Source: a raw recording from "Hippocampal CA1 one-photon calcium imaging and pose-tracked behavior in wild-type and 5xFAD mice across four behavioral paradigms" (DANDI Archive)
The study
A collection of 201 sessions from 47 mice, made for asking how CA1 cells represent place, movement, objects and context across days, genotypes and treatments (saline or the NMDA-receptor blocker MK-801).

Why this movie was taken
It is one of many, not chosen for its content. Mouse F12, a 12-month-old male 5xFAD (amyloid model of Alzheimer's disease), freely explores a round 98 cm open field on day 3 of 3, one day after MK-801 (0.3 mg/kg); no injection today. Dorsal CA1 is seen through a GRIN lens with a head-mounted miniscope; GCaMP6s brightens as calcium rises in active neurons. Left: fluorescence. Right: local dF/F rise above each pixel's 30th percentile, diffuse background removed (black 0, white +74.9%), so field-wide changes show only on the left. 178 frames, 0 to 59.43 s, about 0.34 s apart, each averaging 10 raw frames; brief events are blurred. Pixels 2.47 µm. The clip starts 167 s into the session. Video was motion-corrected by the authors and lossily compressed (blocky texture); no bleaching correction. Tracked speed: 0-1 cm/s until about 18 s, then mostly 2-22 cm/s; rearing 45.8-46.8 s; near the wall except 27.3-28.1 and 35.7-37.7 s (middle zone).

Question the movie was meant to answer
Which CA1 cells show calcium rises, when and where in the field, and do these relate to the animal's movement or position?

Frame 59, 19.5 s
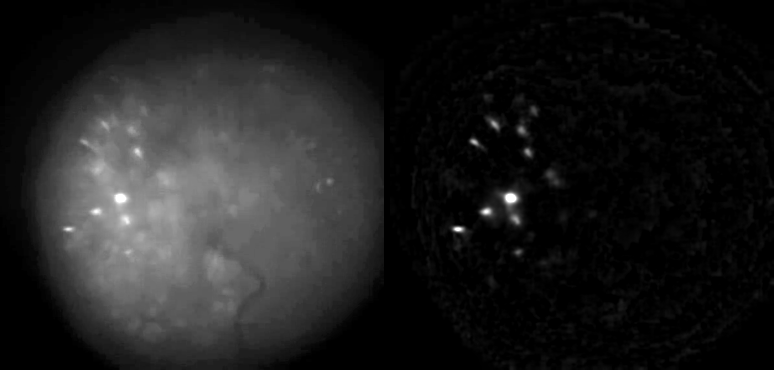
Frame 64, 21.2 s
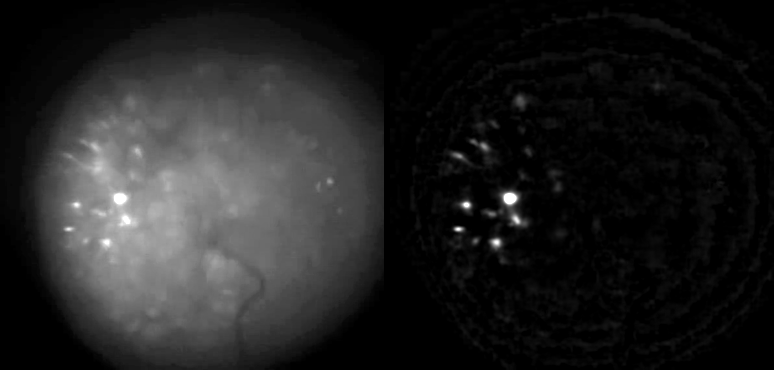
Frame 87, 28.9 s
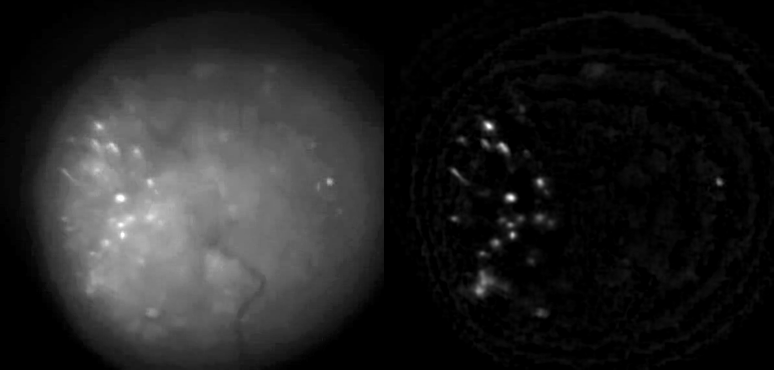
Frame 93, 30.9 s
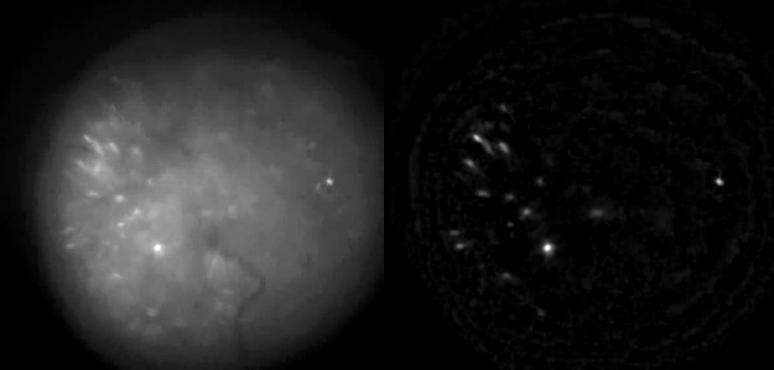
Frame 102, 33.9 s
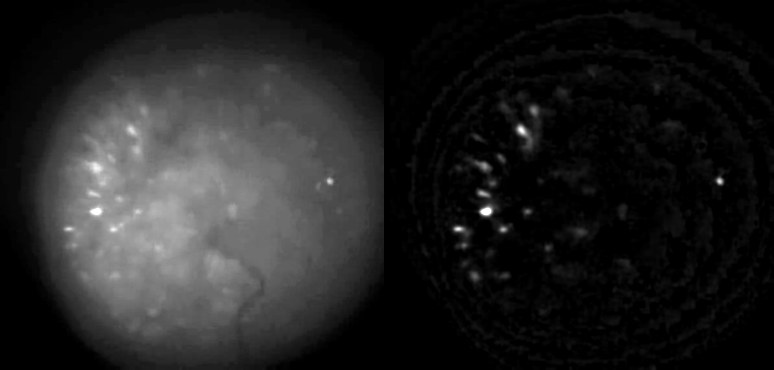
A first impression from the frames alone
Nearly the same five-structure constellation is lit at 19.5 s and again at 57.4 s, with part of it at 42.3 s. In the close-ups at 19.5 and 57.4 s, five bright structures occupy matching positions: the elongated soma, central soma, its two neighbours and the edge soma. At 42.3 s the central soma, its partner and the edge soma are active, with the neighbour lit shortly before. The notes treat part of this as a returning trio, but the sampled frames suggest a larger unit recurring about every 15-23 s. At 33.9 s two members, the 7.7 s soma and the edge soma, are active without the central pair, so the unit can split. Repeated visits to one wall segment would explain it. A stable ensemble reactivated with movement bouts is the alternative, and in a 12-month 5xFAD mouse such stability would be informative.

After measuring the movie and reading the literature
Only two of five bright spots return together
Five bright spots in one mouse's hippocampus are lit together twice, about 37 seconds apart, but mostly because separately started, slowly fading signals overlap; only two neighbouring spots brighten nearly together more than twice, in three of one spot's four rises.

The first reader saw five bright CA1 structures in matching positions at 19.5 and 57.4 s and proposed a unit returning every 15-23 s. What would decide the cause could not be run: wall angle, heading, the full session and the authors' traces are absent.

The positions are right. The image is stable to 0.2 px, centroids match within about 2 px, and all five exceed a quarter of their peaks in two episodes only. The descriptions of 42.3 and 33.9 s are also correct.

Timing does not support a five-part unit: in 0 of 2 episodes do all five start together. At 19 s four start within about 0.3 s, while the elongated soma is fading from a 15.4 s event at rest. At 57 s the starts spread over 5.4 s. Nine of the ten pairs have rise correlations of 0.23 or less. The clip is crowded: when all 74 structures are shifted within rest and movement, 300 of 300 shuffles contain distant frame pairs sharing five or more (median 1,020; observed 1,087).

Some measurements lean the other way. These exact five coincide twice in only 0.3% of shifts, and whole-pattern similarity between the two times is high (97.6th percentile); without the five it drops to p 0.31, or 0.03 by the z-scored version. The five were picked after the event.

One pair survives. Central and the spot just beyond it start within about a frame at 19.1, 42.0 and 56.1 s: 3 of central's 4 rises. The rise profile shows two peaks with a dip, and at 26.9 s central rises nearly alone, so plain glow is unlikely. But the strict pair test finds this pair in only 5 of 8 settings, because the second spot also has small rises alone. One neuron seen twice remains open. Two cells with shared drive or overlapping fields is inferred.

Averaging ten frames hides lags under 0.34 s, both panels clip at the central spot, and three joint events in a one-minute excerpt cannot show stability.

Path lengths of about 201 and 155 cm between joint events, against a 308 cm perimeter, exclude only simple successive laps. In all five other movies, distant times commonly share five structures; strict pairs beat shuffle in one, a wild type. Nothing here concerns 5xFAD or MK-801 specifically.

The record reports nothing on this and no source paper was found. Recurring CA1 pair coactivity is known, as is repetitive population activity, and neighbour similarity can be bleed-through. The result is ordinary.

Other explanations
1. Repeated visits to one wall segment (place fields), for the five: about 12%. Untested. From 2 s speed bins, path between pair events is about 201 and 155 cm against an outer perimeter of 308 cm, which argues against successive full laps but not back-and-forth visits. Lead and elongated also fire while the mouse sits still before 18 s.

2. Stable five-cell assembly reactivated with movement: about 8%. Against: staggered starts, weak pair correlations, firing at rest. For: the against-list above, and clip-wide 99th-percentile similarity 0.725 against 0.566 under circular shuffle, p 0.000, falling to 0.668, p 0.066 within state.

3. For the pair, crosstalk or one neuron (for example soma and dendrite) seen twice: about 30%. For: 24 px (about 59 um) apart, one-photon scatter, joined correlation footprint, whole-trace correlation 0.94 at 42-46 s and 0.90 at 56-59 s, and a shallow dip at 19.1 s. Against simple glow: two peaks with a dip; in three joint events the rise at beyond (104, 96, 72) is higher than at every other point on the same-radius ring (at most 82, 47, 14); at 26.9 s central rises almost alone; beyond has small rises at 0.7 and 2.7 s without central. A branch that sometimes fails is not excluded.

4. Chance for the pair: about 15%. A rough random-onset model gives p 0.0007 for three matches, about 1.9 expected over 2,701 pairs. Shift nulls using actual onsets give 0.02-0.18 strict pairs expected, but the central-beyond pair passes the strict test in only 5 of 8 threshold and panel settings, and total strict pairs exceed the null at p below 0.05 in 6 of 8.

5. Motion, splice or display: under 3%.

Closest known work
Nearest opened: PMC10842170. CA1 calcium imaging in mice; coactivity of cell pairs on a 1 s scale recurs, differs between environments and is only partly explained by place tuning. Same: repeated coactivity of CA1 pairs in moving mice. Differs: many cells, trials and weeks with position removed; here one pair in one minute. Left as new: nothing beyond one uncontrolled example in a 5xFAD mouse.

PMC6971911 (opened): repetitive CA1 population activity in exploring mice by time-by-time correlation and NMF. Same kind of measurement; protocadherin mutants.

PMC12933062 (opened): two-photon CA1 in freely moving mice finds neighbours no more similar in place firing than distant cells, and warns that earlier neighbour similarity could be signal bleed-through. Differs: tests place firing, not shared onsets.

PMC12517686 (abstract only): synchronous CA1 ensembles in 25 ms windows, below this movie's resolution. PMC6978514 (abstract only): reduced entropy of CA1 firing patterns in APP/PS1 mice. PMC12405281 (abstract only): one-photon imaging in 5xFAD fear conditioning.

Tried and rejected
- Motion and repeated frames: rejected.
- Whole-pattern recurrence: the best far similarity (0.904, frames 70 and 132) is below shuffled maxima (median 0.946, p 0.83) and is not the claimed times.
- 42.3 s as the same pattern: z-scored similarity to 19.5 and 57.4 s is 0.06 and 0.055. Against this, the broader 19-22 and 42-44 s averages correlate at 0.42.
- A 15-23 s rhythm: the pair's joint starts give two intervals, 22.9 and 14.1 s; too few.
- Strict pair test as detector: finds central-beyond in 5 of 8 settings; it misses it at 20% (both panels) and at 30% on the raw left panel, because small rises of beyond at 0.7, 2.7 and 28.5 s then count.
- A faint spot at (161,172) rises 18.6 and 25.0 grey levels with the pair at 19.1 and 56.1 s but 6.0 at 42.0 s; not pursued.
- Excerpt and processing: 10-frame averaging hides lags under 0.34 s and can make near-synchronous rises look simultaneous; compression and clipping blunt amplitudes; a 59 s excerpt chosen without regard to content leaves only 3 joint events, so repetition over the session is unknown. The right panel's background subtraction does not create the pair, which is in the raw left panel.

